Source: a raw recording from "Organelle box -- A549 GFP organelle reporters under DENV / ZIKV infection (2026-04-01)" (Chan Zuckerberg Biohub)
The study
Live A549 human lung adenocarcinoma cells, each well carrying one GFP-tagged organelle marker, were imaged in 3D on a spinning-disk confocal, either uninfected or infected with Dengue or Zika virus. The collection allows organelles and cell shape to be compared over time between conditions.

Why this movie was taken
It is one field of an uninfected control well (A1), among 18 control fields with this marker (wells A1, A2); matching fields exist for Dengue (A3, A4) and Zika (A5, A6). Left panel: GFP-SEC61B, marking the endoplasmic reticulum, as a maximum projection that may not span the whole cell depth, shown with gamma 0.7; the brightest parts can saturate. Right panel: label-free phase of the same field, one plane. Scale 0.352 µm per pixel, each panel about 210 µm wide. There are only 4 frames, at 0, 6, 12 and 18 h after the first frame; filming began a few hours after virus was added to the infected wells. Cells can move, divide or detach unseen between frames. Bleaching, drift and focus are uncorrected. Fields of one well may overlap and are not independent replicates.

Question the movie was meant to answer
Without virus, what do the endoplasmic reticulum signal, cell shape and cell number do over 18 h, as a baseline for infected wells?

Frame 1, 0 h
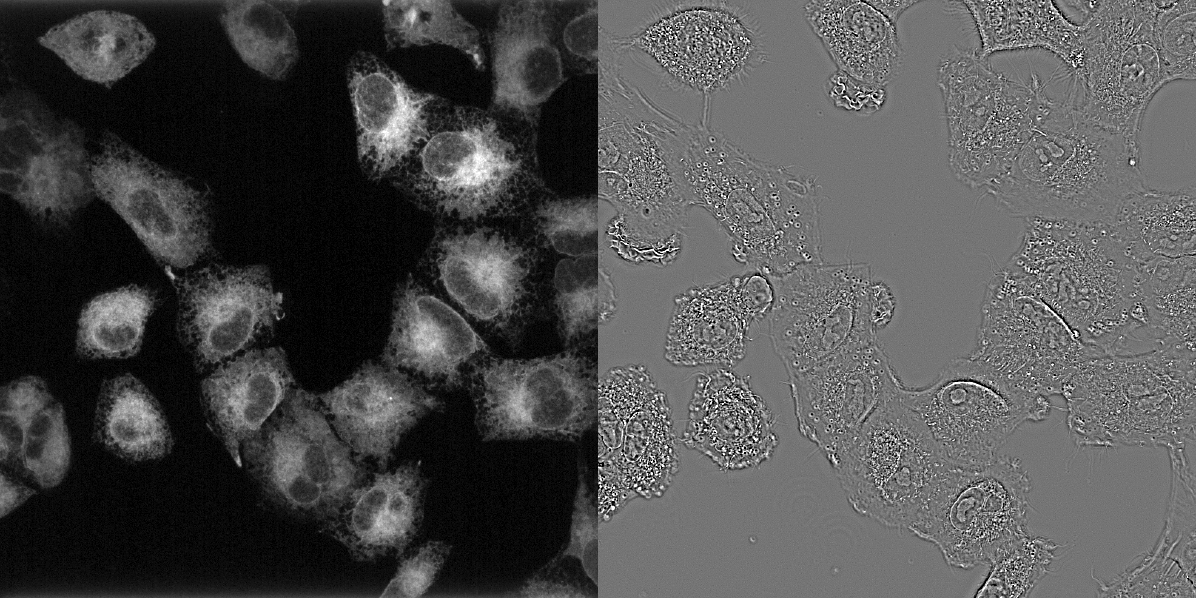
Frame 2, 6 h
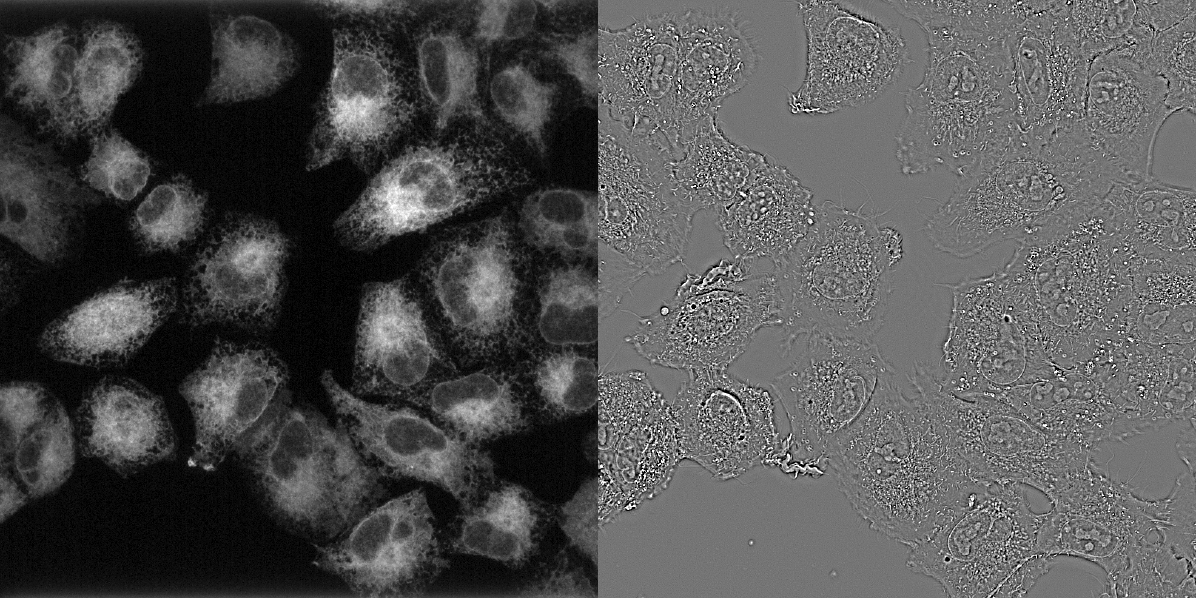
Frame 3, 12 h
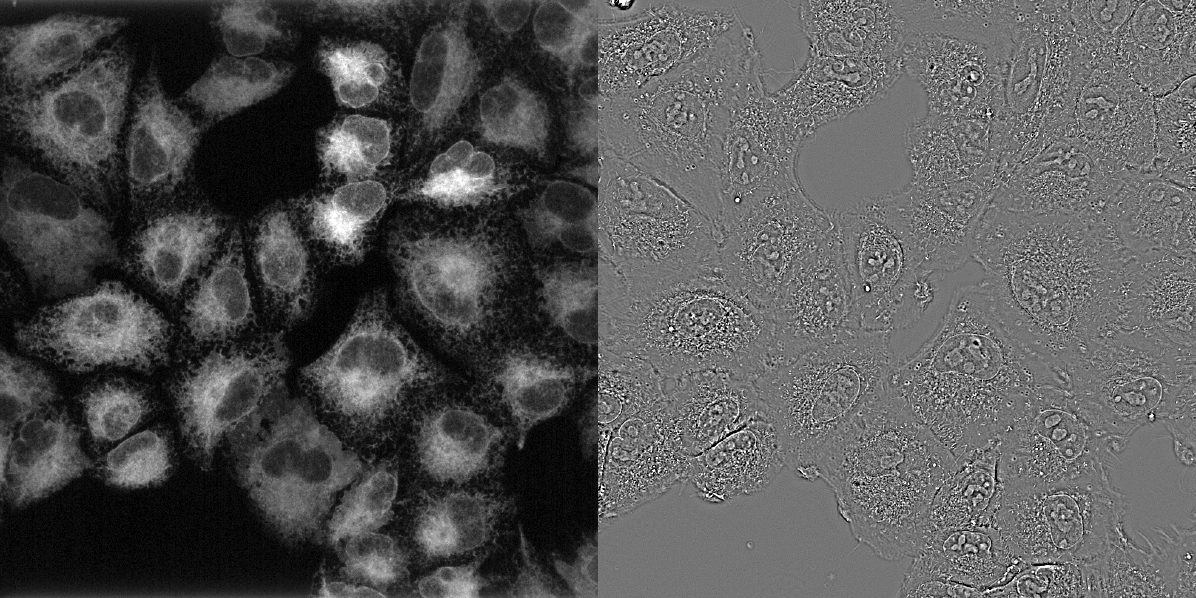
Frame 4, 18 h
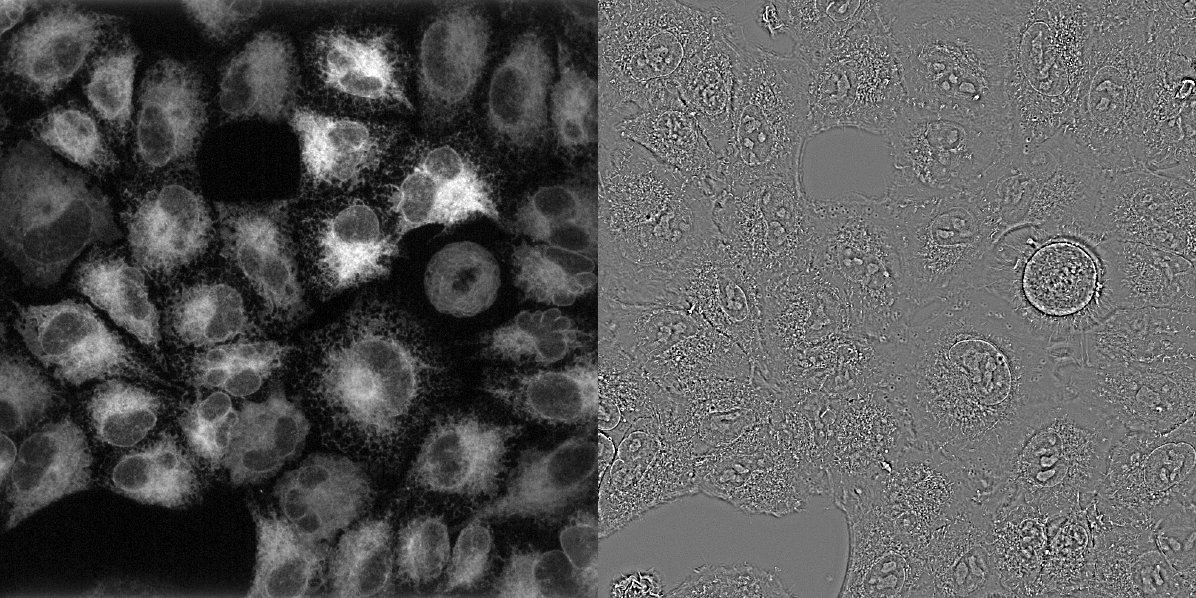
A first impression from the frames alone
Both presumed sisters have strongly fragmented nuclei, although one candidate mother had a smooth oval nucleus. At 18 h, one small cell has about five or six separate bodies, each rimmed by SEC61B, and the small cell beside it also has several. At 12 h, one cell with a single smooth oval nucleus lay in their place. A second presumed pair near the right edge also has many-lobed nuclei. SEC61B on each rim suggests separate nuclear-envelope compartments or deep lobes. If both sisters are affected, a shared mitotic fault (scattered chromosomes, multipolar spindle, envelope reassembly around separate groups) is more likely than local squeezing of one nucleus. In other cells, ER-wrapped chromosomes outside the spindle zone favour micronuclei. The marker or light exposure could contribute, and this would confound nuclear phenotypes in the virus wells. Lineage is inferred across a 6 h gap.

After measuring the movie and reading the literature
Many-lobed nuclei become commoner in some uninfected fields
In four filmed fields of uninfected lung cancer cells, nuclei with three or more lobes or pieces went from 1 of 94 scored at the start to 23 of 152 at 18 h, rising in three of the fields, but whether faulty cell division, crowding or something else causes this was not tested.

What could not be tested comes first. No division of the reported cells was filmed, no DNA is labelled, and only a projection is available. So sisterhood, cause and the separateness of the bodies are inferences.

The structures themselves are real. At 18 h the lower-centre pair has about five bodies in one cell and three in the other; seven of eight have a SEC61B rim about twice the lumen, and random ER spots in the same cells have none. Projection could make joined lobes look separate, but it would not create these rims. At 12 h one smooth oval nucleus lay there, beside a binucleate cell that serves as landmark. The right-edge pair is similar in part: one nucleus is a flower of joined lobes, and the earlier nucleus there was notched at 6 h.

The clusters sit within a wider change. In four control fields, nuclei with three or more bodies or lobes were 1 of 94 at 0 h and 23 of 152 at 18 h. Three fields rise and A2 field 3 does not (1/19, 1/34). One scorer who had seen the frames picked and scored the nuclei, and some early nuclei were blurred, so flattening may add to the rise.

Does division cause it? Both clusters are two small cells replacing one, and many-lobed cells neighbour each other more than chance in the pooled fields (9 of 23 against 3.9 expected, p = 0.025). Yet this falls to p = 0.17 in the main field alone and p = 0.06 without it. Four other presumed young pairs, followed one frame further, gave 0 of 8 many-lobed cells, though one has an extra small body and another a second lobe. Division is therefore not regularly followed by this state; a fault in some divisions remains possible. Many-lobed cells also lie closer to neighbours (27.5 against 31.2 µm), which fits crowding as well as recent birth.

In the literature, ER-wrapped chromosomes become micronuclei in GFP-SEC61B cells, membrane held on chromosomes gives misshapen nuclei, and strong blue light prolongs mitosis, under imaging every three minutes. These are known kinds of event, and none is shown here. The record says nothing of nuclear shape, and ten searches found no such count in this line.

The useful residue is practical: in this collection a many-lobed nucleus alone should not be read as a viral effect, because three of four uninfected fields acquire them too. The Dengue movie looks more lobed still by eye, but I did not count it. Minute-scale imaging with a DNA label, and unimaged, unlabelled cells fixed at 18 h, would decide the cause.

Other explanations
1. Crowding or squeezing, about 25% as main cause of the rise. For: many-lobed cells have closer neighbours (27.5 against 31.2 µm, p = 0.004). Against: A2 field 3 has 1/34 at 18 h; A2 field 8 has 9/45 with little spacing difference (27.5 against 28.0). Young daughters would also lie close, so this does not separate the two.
2. Lobes moulded round the juxtanuclear ER in interphase, about 15%. For: flower-shaped nuclei curve round bright ER. Against: cell A's bodies lie on both sides of it.
3. Better visibility of rims as cells flatten, about 15% as main cause of the rise: some 0 h nuclei were blurred. Not excluded.
4. Projection of one nucleus crossed by ER strands or folds: about 5% for the lower-centre pair; the flower's lobes do join.
5. Light or GFP-SEC61B as trigger: could act through any of these; no unimaged or unlabelled control, z-stack light dose unknown.

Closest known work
Nearest opened: PMC9066052 (passages). GFP-SEC61B RPE-1 cells, and HeLa and DLD-1; misaligned chromosomes wrapped in ER often end as micronuclei (39% of such cells). Same marker and outcome class; there DNA was labelled and misalignment was mostly induced. Left as new: only the count of many-lobed nuclei over 18 h in untreated GFP-SEC61B A549 fields; no mechanism.
PMC7773337 (passages): LAP1 overexpression keeps membrane on mitotic chromosomes and gives misshapen post-mitotic nuclei; different protein. PMC2851613 (passages): HeLa under replication stress; micronuclei from lagging chromatids or bridges, and micronucleated cells can give daughters with more. PMC5870926 (passages): KPNA7 depletion gives lobulated nuclei; 17% abnormal already in control Hs700T. PMC10620154 (passages): strong 488 nm light prolongs mitosis in RPE1, imaged every 3 min. PMC10822581 and PMC13761373: abstracts only.

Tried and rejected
Random ER spots as rim check: no rims. Calling the right-edge flower fragmented: rejected, lobes join. Lobed nuclei as the usual result of division here: not supported, 0 of 8 cells in 4 followed presumed pairs. Two further candidate sites in that call were set aside because identity across frames was unclear: a many-lobed cell in A1 field 0 at 18 h, and a cluster in A2 field 8; a rounded-cell site in main at 0 to 6 h gave no readable nucleus. Crowding as sole cause: not supported by A2 field 3, but associated overall. Neighbour matching outside the main field: p = 0.06, not claimed. Virus movies not counted, since viral ER changes confound them. 6 and 12 h were not counted.

